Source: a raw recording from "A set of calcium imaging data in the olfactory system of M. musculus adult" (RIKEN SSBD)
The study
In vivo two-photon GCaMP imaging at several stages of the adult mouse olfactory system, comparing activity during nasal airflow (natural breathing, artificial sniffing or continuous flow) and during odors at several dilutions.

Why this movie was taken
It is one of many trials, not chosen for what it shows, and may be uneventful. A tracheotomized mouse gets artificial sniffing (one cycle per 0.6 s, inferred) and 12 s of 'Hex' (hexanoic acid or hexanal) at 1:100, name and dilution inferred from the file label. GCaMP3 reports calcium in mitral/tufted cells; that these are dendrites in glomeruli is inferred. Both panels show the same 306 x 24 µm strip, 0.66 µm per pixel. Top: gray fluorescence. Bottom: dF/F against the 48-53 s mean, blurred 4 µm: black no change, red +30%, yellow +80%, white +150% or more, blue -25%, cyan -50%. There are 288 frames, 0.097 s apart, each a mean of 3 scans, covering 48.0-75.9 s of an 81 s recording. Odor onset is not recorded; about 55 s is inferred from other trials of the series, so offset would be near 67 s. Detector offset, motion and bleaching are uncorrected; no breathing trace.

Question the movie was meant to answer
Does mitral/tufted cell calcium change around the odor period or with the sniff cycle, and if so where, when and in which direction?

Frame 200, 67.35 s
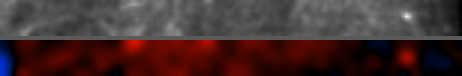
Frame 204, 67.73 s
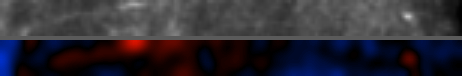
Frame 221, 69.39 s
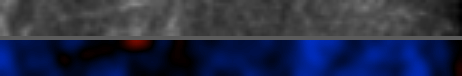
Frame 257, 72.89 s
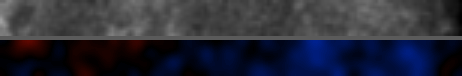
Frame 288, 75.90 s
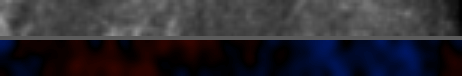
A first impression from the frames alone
After odor, only the dark-edge tufts fall below baseline and lose their airflow rhythm, and the two recover together. Seen: calcium drops to about 9-13% below baseline at 68-71 s with a limit at the gap border, and the 0.6 s swing nearly vanishes, while bright-process tufts still swing by about 2%. At 67.83 s the gap and bright-process tufts are slightly above baseline as the dark-edge tufts are already below. Level and rhythm partly return by 76 s. The deepest lows lie where the odor response was largest. Known: mitral/tufted calcium can fall with reduced sensory glutamate or through local inhibition. Inference: receptors or axons adapted by odor may stop following airflow, so the low could be loss of an ongoing airflow drive rather than active inhibition.

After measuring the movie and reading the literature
After an odor, one glomerulus stops following airflow
In all four trials of one mouse olfactory bulb field, when a 12-second odor ended, one patch of output-neuron dendrites dropped below its resting calcium level and almost stopped following the artificial sniffs for about 3-4 seconds, while neighbouring patches on average kept half or more of their rhythm; why is untested.

The cause of this effect could not be tested: no trial without odor, no sensory-axon movie, no receptor block and no calcium-insensitive label was offered. What follows is a repeated observation in one field.

Mitral and tufted cells receive sensory drive even without odor, partly because many sensory neurons respond to moving air. Here one dendritic territory falls below its resting calcium level after a 12-s odor and almost stops following artificial sniffs. This happened in 4 of 4 trials. Level fell by 14-18% on the displayed gray scale, which exaggerates the percentage, and the 1.67-Hz rhythm fell to 11-19% of its former size. Before and after values do not overlap. The border is sharp, and the patch crosses baseline at about 67.5 s, more than a second before the bright-process area in most trials.

Three parts of the first reading are too strong. Neighbours lose rhythm too: left tuft keeps 42-84%, bright-process area 38-74%, gap 31-97%. Recovery is not joint: rhythm returns to 50-60%, whereas 16-48% of the level drop is regained. And the dip follows odor response only inside the patch (r -0.70 to -0.92), not along the strip (r -0.04 to 0.37), since equally responsive left tufts do not dip comparably.

Image shift, saturation and bleaching do not explain a bounded loss of brightness modulation. Averaging three scans hardly dampens a 0.6-s rhythm and does so equally before and after. The excerpt's 5-s baseline makes depth sensitive to drift, notable in movie 16, and its end hides full recovery.

The reader's inference was loss of airflow drive. In the patch, a level-rhythm line fitted without post-odor data predicts the low within about 3 points in 4 of 4 trials. But the same approach fails in the bright-process area in 4 of 4 and in the far spot of movie 18, and late levels are lower than predicted in 4 of 4. Inhibition of the same glomerulus, or low indicator sensitivity at low calcium, could produce the same pairing. I rate loss of drive at about 50% and adaptation of the receptor's airflow response specifically at 27%.

Post-odor suppression of odor-excited glomeruli is already published (PMC13066794); suppression by reduced glutamate drive (PMC8059884) and airflow-supported resting activity (PMC13116878) are too. What remains is the near-loss of the sniff rhythm in one patch. The likely source, Iwata et al. 2017, could not be read and may show it.

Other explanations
1. Inhibition of this glomerulus's mitral/tufted cells (periglomerular or granule), shunting the rhythm or lowering calcium into GCaMP3's insensitive range. For: explains level and rhythm together; PMC13066794 proposes local inhibitory circuits for post-odor changes. Against: only that the depth does not require it. About 30%; may coexist.
2. Intrinsic after-hyperpolarization or adaptation of mitral/tufted cells. For: within the patch the dip scales with odor response in 4 of 4. Against: left tufts with equal responses do not dip comparably. About 12%.
3. Sniff pump change or residual odor. Against: left dark hole keeps about 1.0 and left tuft about 0.7 of the rhythm on the same clock. This control is imperfect, as the left edge may contain motion or out-of-focus light, and a partial fall of rhythm in all areas leaves room for a small common change. About 3%.
4. Focus change, movement or bleaching. Against: sharp border, multiplicative loss, 4 of 4 repeats, partial return. About 3%.
5. Blood-volume absorption after activation. Could lower brightness but should not erase the rhythm, and equally active left tufts do not darken. About 2%.

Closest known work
Nearest: PMC13066794 (opened): mitral/tufted dendrites in awake mouse glomeruli; glomeruli excited by odor are suppressed after it ends. Same: the drop below baseline. Left as new: near-loss of the sniff rhythm in the same patch and its partial return, for which I found no passage there.
PMC8059884 (opened): mitral/tufted suppression often accompanies glutamate falling below baseline, read as reduced drive. Differs: mostly during odor.
PMC13116878 (opened): resting glomerular calcium depends on nasal airflow and sensory neuron firing. Differs: nostril plugging over minutes, no post-odor rhythm.
PMC4585128 (opened): 30-s odor lowers later odor responses through reduced peripheral input. Differs: tests odor pulses, not airflow.
PMC5719977 and PMC8474650 (opened): odor adaptation; no matching passage found.
PMC5179112, PMC7335155 (abstracts only): respiration gating; antagonism in sensory neurons.

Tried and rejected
Loss of rhythm confined to the patch: rejected, neighbours lose some too. Joint recovery: only partly held. Whole-strip scaling of dip with odor response: rejected in 4 of 4. One level-rhythm rule for all areas: rejected, fails in the bright-process area in 4 of 4. Motion as source of the patch rhythm: not supported. Pure bleaching: rejected, with drift noted in movie 16. Dark hole as calcium-free control: rejected, it rises about 100% with odor.

